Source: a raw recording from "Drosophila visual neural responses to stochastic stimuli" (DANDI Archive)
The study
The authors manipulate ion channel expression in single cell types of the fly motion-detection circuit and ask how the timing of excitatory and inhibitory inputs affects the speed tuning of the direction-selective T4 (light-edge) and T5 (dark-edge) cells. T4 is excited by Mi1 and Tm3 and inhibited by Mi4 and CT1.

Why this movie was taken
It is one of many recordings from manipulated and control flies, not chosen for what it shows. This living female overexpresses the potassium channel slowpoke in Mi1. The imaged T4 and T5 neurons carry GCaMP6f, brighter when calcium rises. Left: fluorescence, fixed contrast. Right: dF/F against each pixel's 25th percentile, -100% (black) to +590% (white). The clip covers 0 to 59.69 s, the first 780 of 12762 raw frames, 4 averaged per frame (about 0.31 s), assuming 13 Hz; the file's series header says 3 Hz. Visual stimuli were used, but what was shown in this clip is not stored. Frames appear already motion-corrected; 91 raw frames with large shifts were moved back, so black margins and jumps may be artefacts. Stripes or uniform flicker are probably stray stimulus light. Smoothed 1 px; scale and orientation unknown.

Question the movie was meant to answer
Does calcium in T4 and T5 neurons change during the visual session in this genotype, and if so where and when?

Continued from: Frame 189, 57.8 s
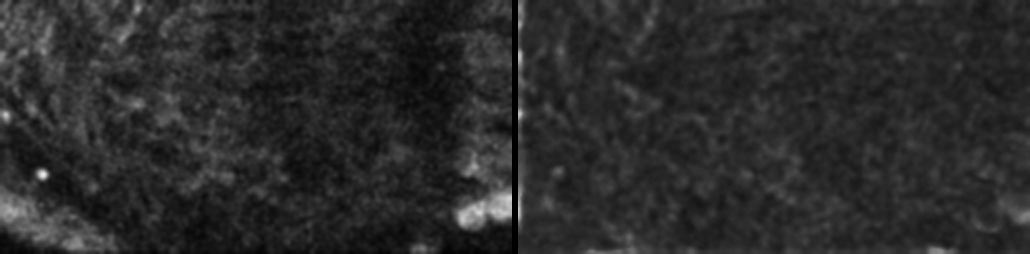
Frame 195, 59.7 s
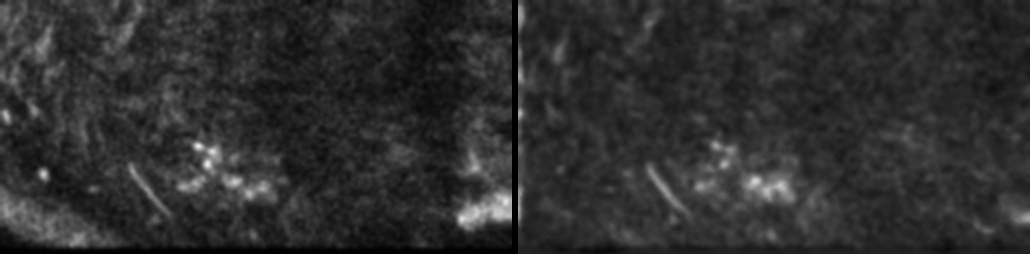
A fifth group of T4 or T5 processes responds as the clip ends, and the calcium signal again moves through the arbor. After quiet frames to 58.8 s, a short forked process brightens at the neuropil edge at 59.1 s, close to where the first episode began. By 59.4 s a patch deeper in the mesh joins it, and by 59.7 s a cluster of compact spots lies nearer the bundle, with a straight neurite, probably a bundle strand, lit beside it. Calcium entering terminals of successive retinotopic columns, and an active cell's neurite, would fit.

This inward order repeats the first and second episodes and is opposite to the third and fourth. Background light is rising again and most other flies of the study are also responding, so a bright edge sweeping in the original direction is the likely drive, mainly through T4. The small round body and both strips largely keep their places, so sideways shift is inadequate, but the large body's outline changes at 59.7 s, so depth change may contribute.

The fifth episode I found missing at 57.8 s was only later, about 14 s after the fourth. Loose recurrence is therefore supported; any slowpoke effect remains unknown.

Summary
T4 and T5 neurons compute motion direction by combining excitation and inhibition that arrive at different times. Depolarisation opens voltage-gated calcium channels, which GCaMP6f reports. Slowpoke in Mi1 should alter the timing of T4's excitation; T5 lacks Mi1 input.

Most of the arbor stayed near resting calcium throughout. Small groups of processes brightened in five episodes, starting near 11.1, 23.4, 33.2, 45.2 and 59.1 s. The first four cleared within a few seconds; the clip ends during the fifth. Each was a travelling wave. The first, second and fifth entered at the neuropil edge beside the bundle's outer end and moved inward; the third and fourth began at the far end and ran the opposite way. The first, third and fourth crossed the field in about 2 s, and the second died out partway. Bundle strands lit up as the wave passed at 12.0, 34.2 and, probably, 59.7 s.

The tissue also moved, with missing data at times and a lasting small depth change between about 35 and 47 s. The separate strip and its round body otherwise kept their places, and the bundle returned to its resting glow at 12.9 s.

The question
Yes. Calcium rises in small groups of T4 or T5 processes in the mesh near the bundle, with a weaker parallel patch across the neuropil, during five brief sweeps. The best evidence is the third episode (33.2 to 35.1 s): swellings brighten in sequence while the strip stays in place, and some, like the bundle strand, dim without losing their outline. Five other flies, including two genetic controls and one with slowpoke RNAi, responded near the same times, most within about 1.5 s, and waves that could be followed reversed between the second and third episodes. This points to a shared visual stimulus rather than movement of one brain. The stimulus itself is not stored, T4 and T5 are not separately labelled, and no slowpoke effect can be read from these onsets at 0.3 s per frame.

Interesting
1. Reversing sweeps. Successive retinotopic cells are probably recruited by an edge moving one way in the first and second episodes and the other way in the third and fourth. Sure of the order, fairly sure of the cause. Test: align the full recording with the stimulus log.

2. Light and dark edges. Stray background light rises around the first, third and fifth episodes and falls around the second and fourth, most clearly in the other flies. Bright edges followed by dark edges would do this, so T4 may dominate the first set and T5 the second (PMC4496578). Moderately likely. Onsets are 10 to 14 s apart, or about 42 to 60 s if the header's 3 Hz is right, which would also slow the sweeps. Test: T4- or T5-specific labelling; speed tuning compared with controls.

3. Bundle strands bright with the swellings. Calcium may enter an active cell's axon or neurite as well as its terminals. Moderately likely at 12.0 and 34.2 s, when strands exceed twice their resting brightness, though continuity between strand and cluster is not seen. Test: sparse labelling with volumetric imaging.

